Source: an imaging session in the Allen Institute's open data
# Thirteen cells that listen to their neighbourhood in mouse motor cortex

When a few excitatory neurons in layer 2/3 of this mouse's motor cortex were made to fire, almost none of the surrounding cells fired with them. Most grew slightly quieter. The exceptions were nearly always the same cells. Thirteen of 507 neurons received 98% of all detectable long-range excitation, and they answered about half of the stimulated sites within 200 µm of them. Later, when the mouse worked for water, these scattered cells became active together as she drank.

I call them followers. They behave like inhibitory interneurons that pool local activity and return it as suppression, although no marker confirms their type. The session was designed around a different cell, a single neuron whose activity earned the water. That neuron had its own surprise: it gained most of the activity it needed in about a minute, as the task locked the network into a state that already favoured it.

## The circuit and the experiment

Layer 2/3 of motor cortex contains excitatory pyramidal cells that connect sparsely to one another and much more densely to a minority of inhibitory interneurons. A burst in one pyramidal cell can therefore spread as excitation or come back as inhibition. The balance determines whether a small group of cells can be active without recruiting everything around it.

The mouse was a female aged four and a half months, in what was logged as her second task session. Neurons were imaged 58 times a second in one plane of primary motor cortex, 150 µm deep. The light-gated channel ChRmine was genetically directed to excitatory cells of the VGLUT2 lineage, together with the calcium indicator XCaMP-G. A virus supplied a second indicator, GCaMP8s, to the cell bodies of neurons of any type. Interneurons should thus be visible but insensitive to the stimulating light.

A laser was aimed at 50 cells, one at a time, for 62 ms every 1.1 s, about 20 times each. This mapping was done before and after a 19-minute task, which was flanked by rests of about four minutes. In the task, a tone gave the mouse 10 s in which the activity of one "conditioned" neuron drove a spout towards her mouth. Once it arrived, a lick released water. Mice typically learn this within minutes, with changes in few cells besides the conditioned one (Daie and colleagues, 2026, preprint).

Activity is given as a percentage of each cell's baseline fluorescence. Distances assume a field of about 0.9 by 0.45 mm. That fits the size of the cell bodies but is half the scale in the session's records. All measurements come from this one session.

## Distant excitation lands on thirteen cells

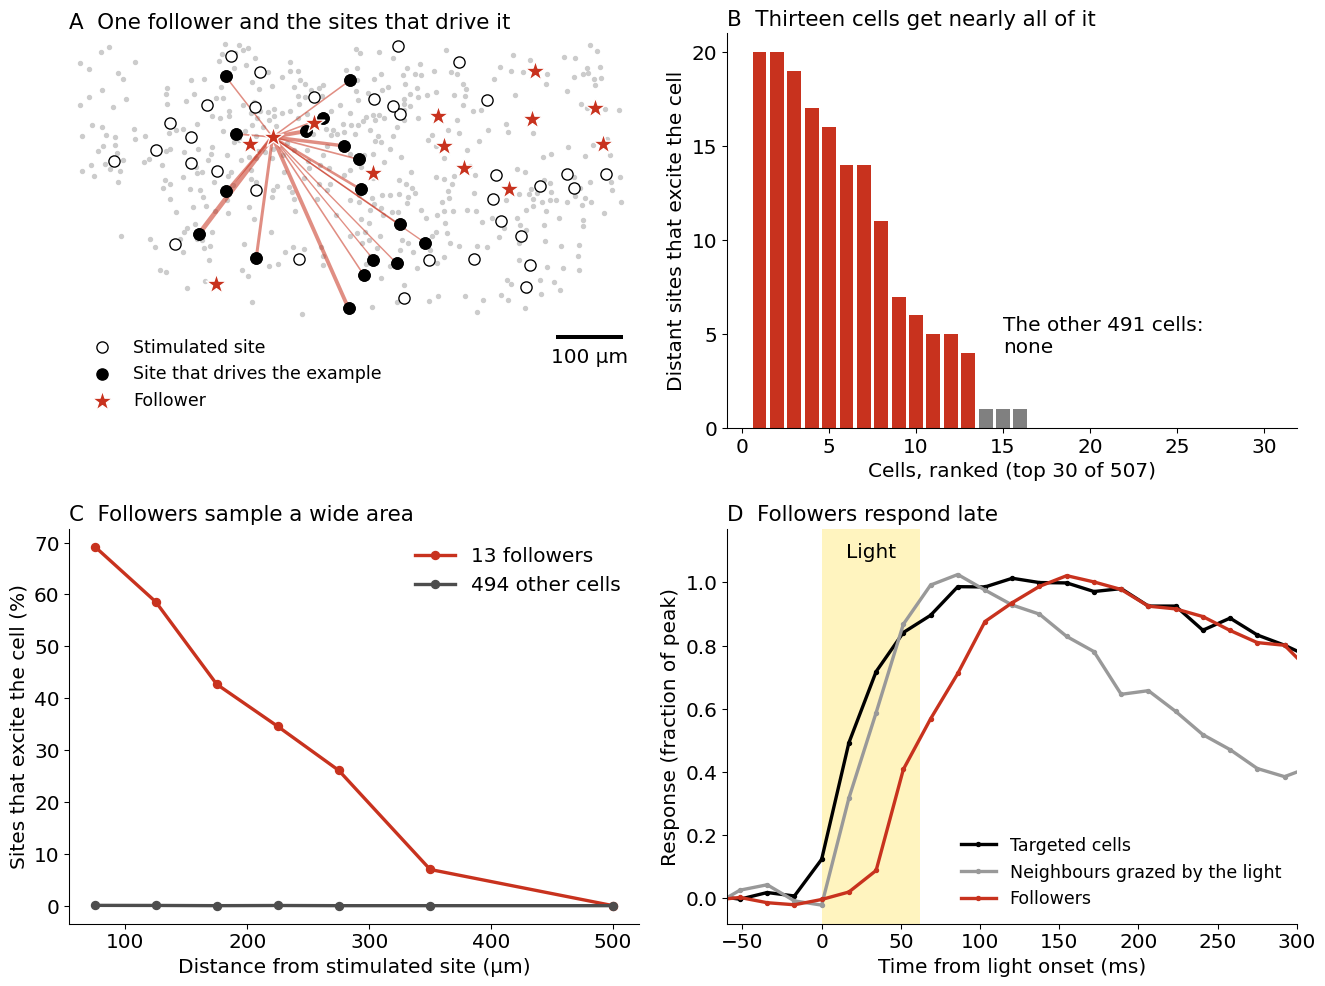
The light drove 48 of the 50 targets, by a median of 277%. It also caught close neighbours, activating on average 2.5 visible cells within 30 µm of the aim point. Each site is therefore a tiny cluster. Direct activation had all but vanished by 40 µm.

Among 24,640 pairings of a site with a cell more than 50 µm away, 161 showed clear excitation, where noise would give about three. Of these, 158 belonged to 13 cells, each driven by between 4 and 20 sites (panels A and B). Three other cells answered one site each, and 491 answered none. The concentration held up in independent trials: twelve cells picked from the first mapping alone received 108 of the 120 excitations found in the second.

A follower answered 69% of sites at 50–100 µm, 43% at 150–200 µm, 26% at 250–300 µm and none beyond 400 µm (panel C). Its median response was 45%. For all other cells together, only 2 of 6,859 pairings at 50–200 µm were excitatory. Forty-three of the 50 sites recruited at least one follower. Seven more objects, dim or at the edge of the field, behaved similarly, so thirteen is probably an undercount.

Distance was not the whole rule. A follower could ignore one site and respond strongly to another equally far away, and these preferences repeated between the two mappings (correlation 0.86). Yet it did not favour targets that shared its resting fluctuations (correlation about zero). The likely basis is dense convergence of local axons, with strengths that are individual but unrelated to joint resting activity.

## Followers respond late, as somatostatin cells would

Targeted cells reached half their peak about 20 ms after the light came on. Neighbours grazed by the beam took about 30 ms. Followers took about 60 ms, and kept rising until about 155 ms, long after the light had ended (panel D).

Stray light is a poor explanation, because even weakly illuminated cells responded promptly. The one follower that lay within 20 µm of two sites responded to them less than it did, on average, to its distant sites. The signal was absent from the tissue around each follower. A startle at the laser would not depend on which site was lit.

Other work suggests an identity. Pyramidal synapses onto somatostatin-expressing interneurons are weak for one spike but strengthen during a burst. Single spikes in living mice recruit parvalbumin interneurons and barely affect somatostatin cells (Jouhanneau and colleagues, 2018). Bursts recruit somatostatin-expressing Martinotti cells, which deliver delayed inhibition to neighbouring pyramidal cells (Obermayer and colleagues, 2018). In anaesthetised mice, firing one pyramidal cell reliably drove about 30% of nearby somatostatin cells (Kwan and Dan, 2012). Rarity, wide convergence and a lag of some 40 ms all fit that pathway.

This remains an inference. Calcium signals may rise more slowly in interneurons, which here should also lack one of the two indicators, and that would mimic part of the delay. A follower's response also did not track its target's from trial to trial, perhaps because the target was driven near its ceiling. And such recruitment is not universal: stimulating single pyramidal cells in visual cortex revealed no reliably driven interneurons in one study (Meyer and colleagues, 2018). The small clusters activated here may be much more effective than one cell.

## The rest of the neighbourhood is suppressed

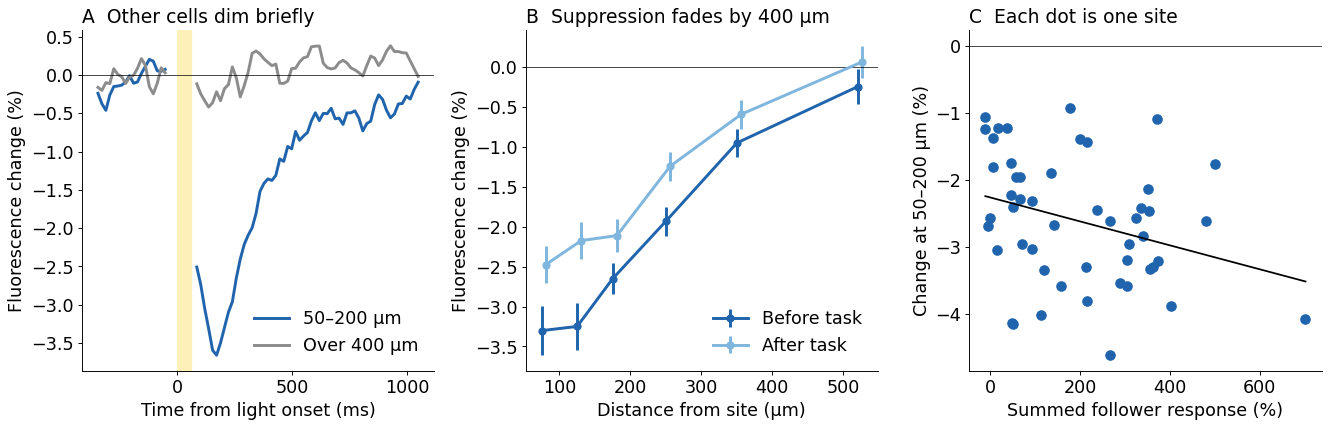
Cells other than followers, lying 50–200 µm from a site, dimmed by an average of 2.5% over the next 0.4 s. The average was negative at every one of the 50 sites. The dip was deepest at about 155 ms and had half recovered by 330 ms. It shrank to about 1.5% at 200–300 µm and disappeared beyond 400 µm, the same reach as the excitation of followers.

With nearby sites pooled, 101 of these 494 cells were individually suppressed and three were excited. The quarter most active at rest dimmed by about 4%, and the quietest quarter by 1.4%. That is expected of inhibition, since calcium can only fall in a cell that was firing. The dip belonged to the cell bodies: it was 2.7% in their raw fluorescence and 0.3% in the surrounding tissue.

Sites that drove followers harder produced somewhat more suppression (rank correlation 0.33, p = 0.02), whereas the size of the target's own response predicted nothing. This fits a two-step path from pyramidal cell to interneuron to neighbours. The visible followers cannot be the whole path, however. The third of sites that recruited them least still caused a 2.2% dip, against 2.9% for the top third. Interneurons outside the imaged plane presumably supply much of it.

A suppressive surround is also known from auditory and parietal cortex (Khoury and colleagues, 2025). Here, a burst in two or three visible cells measurably quietened a patch more than half a millimetre across.

## Followers join together when the mouse drinks

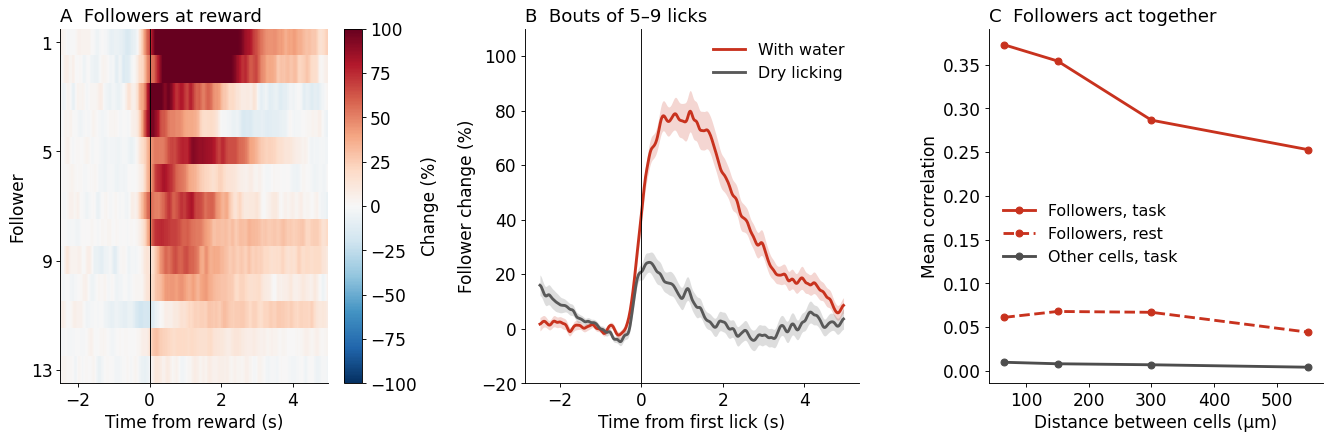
The followers were identified only by their responses to stimulation, yet they also acted alike during behaviour. Eleven of the 13 were activated around reward, compared with 21% of other cells. Among cells equally active during the task, about five of 13 would be expected (p < 0.001). Their median rise was 55%, against 19% in the other reward-activated cells.

The group responded on 87 of 88 rewards, with no steady decline across the task. Its activity began about 0.2 s before the tongue touched the spout and fell to half by 2.4 s afterwards. Followers were not activated by the start tone or during the spout's final approach.

Because the rise preceded contact, it cannot be purely a response to water. Lick count does not explain it either. In bouts of five to nine licks, followers rose by 72% when water came and by 16% when the spout was dry (panel B). Expectation, swallowing or more vigorous mouth movements could each account for the difference.

During the task, pairs of followers had a mean correlation of 0.31, and still 0.25 when more than 400 µm apart. At rest the figure was only 0.06. Pairs of other cells averaged about 0.01 when close and under 0.005 when far apart, in either condition. What united the followers was their shared response at the spout. Away from drinking and licking their correlation was just 0.07, and the 13 other cells most driven by reward were about as correlated over the task as they were (0.28).

Followers thus appear to work at two scales. A local burst recruits those nearby, and drinking recruits them across the field. They may simply be summing the many local cells active during drinking, or they may receive a common outside input. VIP interneurons, another inhibitory class, respond to reward across the cortex (Szadai and colleagues, 2022), so this behaviour does not itself confirm the somatostatin guess.

## The map barely changed over seconds or over the hour

Followers did not tire. A follower driven 1.1 s earlier responded just as strongly to the next site (ratio 1.00). Across each 19-minute mapping, the responses of both targets and followers stayed within 10% of their means. Any adaptation in this pathway either recovers within about a second or is too small to see.

The task left the pathway largely intact. The mean follower response was 57% before and 56% after. The pattern of which site drove which follower correlated at 0.80–0.82 across the task, only slightly below the 0.85–0.86 between halves of one mapping.

Individual followers did change, from a 40% loss to a 37% gain. But these changes closely tracked each cell's baseline brightness (rank correlation about 0.85). A drift in focus or in steady firing explains that more simply than altered synapses. The surrounding dip went from about 3% to 2.2%, but distant cells shifted in the same direction, and the contrast between near and far did not reliably change (p = 0.15).

No site detectably excited the conditioned neuron or changed its effect on that cell. Daie and colleagues did find learning-related changes in connectivity, stimulating groups of ten cells and comparing across days. Fifty small sites could easily miss such changes. The stability seen here applies to the strong pathway onto followers.

## The conditioned neuron jumped at once, then rose further for a while

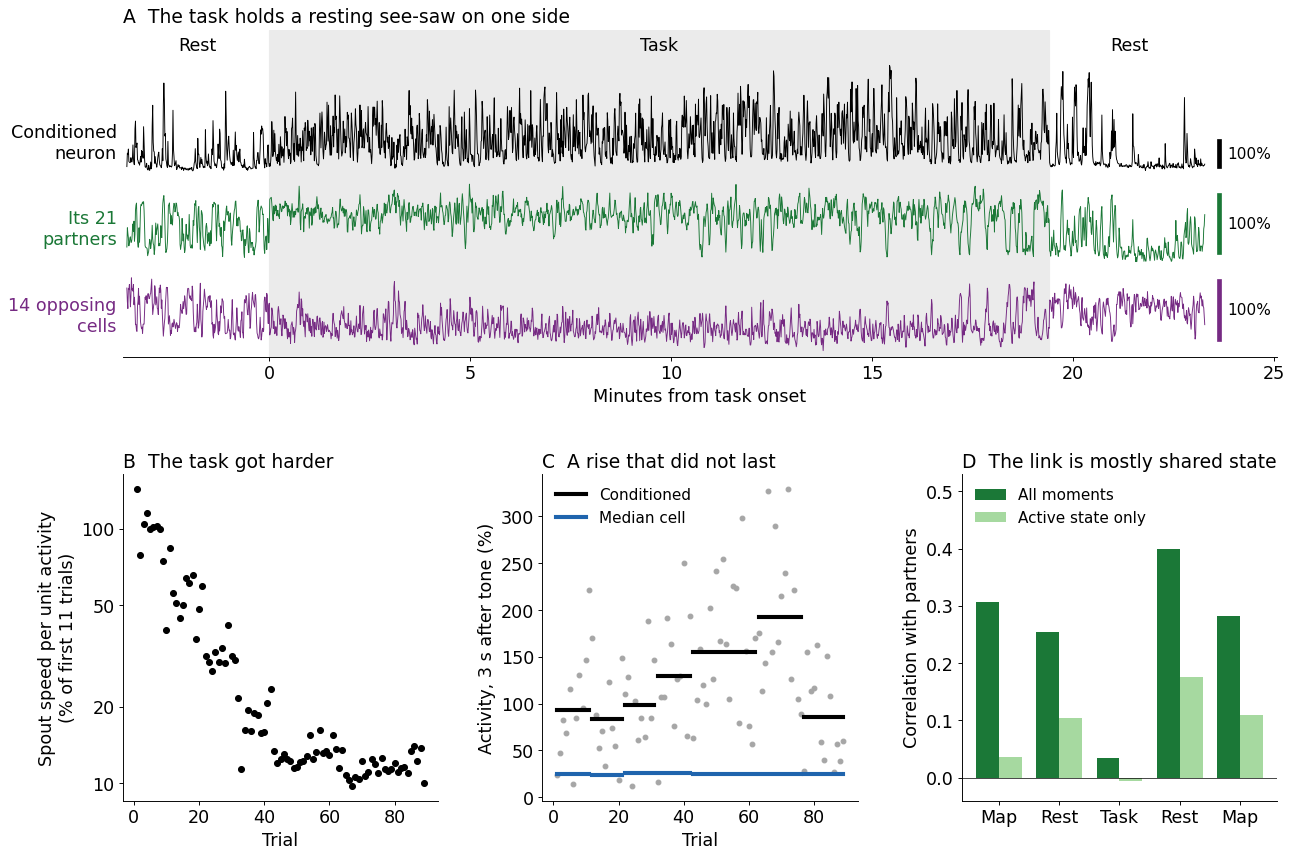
The spout followed the conditioned neuron with a lag of 0.36 s, and the mouse earned water on 88 of 89 trials. The spout's median travel time nevertheless grew from 1.3 s in the first 11 trials to 6.0 s in the last 27. The cause lay in the apparatus. Spout speed per unit of activity fell in steps to about a tenth of its starting value (panel B), presumably because the experimenter kept raising the difficulty.

The neuron's largest change came at once. Its mean activity rose from 32% at rest to 89% over the first five trials, which took 69 s, and averaged 111% over the first eleven. Played through the final, hardest setting, activity from the preceding rest would have brought the spout in on time in 13% of attempts, and activity from the first mapping in 39%. Activity from the first eleven trials would already have succeeded in 94%, and from the next ten in 68%. Most of what the task would demand was there from the start.

A slower change followed (panel C). Activity in the three seconds after the tone rose from 91% in trials 1–21 to 151% in trials 43–89. This was the third largest increase among the 507 cells, although about one cell in ten rose as much relative to its own variability. The median cell barely changed, and neighbours within 100 µm gained three percentage points. The neuron's activity after reward changed little, from 98% to 108%, so the increase was concentrated where it moved the spout.

That pattern suggests learning but does not establish it, because the neuron also waxed and waned over runs of trials (p about 0.1 when blocks of seven are compared). Its level between bursts rose too, by about ten points. And the gain did not last: after reaching 197% in trials 63–76, activity fell to 88% in the final 13 trials. Satiety is a possible cause. Licking had by then dwindled from 25 to 7 licks per trial, though most of that decline came while the neuron's activity was still rising.

## The task held the network in a state that favours this neuron

Without any task, part of this network see-sawed (panel A). Twenty-one cells rose and fell with the conditioned neuron, and fourteen did the opposite. Both groups were identified during the first mapping. In the two later rests they alternated over seconds, with correlations between the groups of −0.74 and −0.55. Brain movement is an unlikely cause, since the opposition was absent from frame to frame, and the partners brightened by half while the tissue around them changed by less than 2%.

The task held the see-saw on one side. The partners stayed near 65%, against 44% and 20% in the two rests. The opposing cells sank to 22%, against 50% and 61%. Across the population, the more a cell had fluctuated with the conditioned neuron beforehand, the more the task activated it (rank correlation 0.49). The alternation returned in the last quarter of the trials, as licking waned. It probably reflects switching between an active, alert state and a quiet one, though no pupil or body measurements were available to check.

This offers a mechanism for the neuron's immediate jump: it belonged to the side that the task switched on. The active state, with the partners on top, filled 28% of the rests and second mapping but 93% of the task. In those periods without a task, the neuron averaged 69% in the active state and 16% in the quiet one. Simply staying in the active state would therefore supply roughly half of its rise. The task added the remainder, lifting it to 118% within that state.

The state was also most of what the neuron shared with its partners. Its mean correlation with them fell from 0.26 at rest to 0.03 in the task, then recovered to 0.40, largely because the state stopped switching and then resumed (panel D). Within active spells the correlation was only 0.04–0.18 even outside the task, against about zero during it. In such spells the other imaged cells together predicted less than a tenth of the neuron's fluctuations, whether the mouse was working or being mapped. Its correlations with licking (0.12) and with the followers (0.07) during the task were weak.

My guess is that a broad state signal raised the neuron's excitability, while input from outside the imaged plane timed its bursts. A circuit that answers local bursts mainly with inhibition would help keep those bursts from spreading to neighbours. This session shows both the suppression and the largely private bursts, but not that one causes the other. Labelling the followers, and silencing them during the task, would test the link.

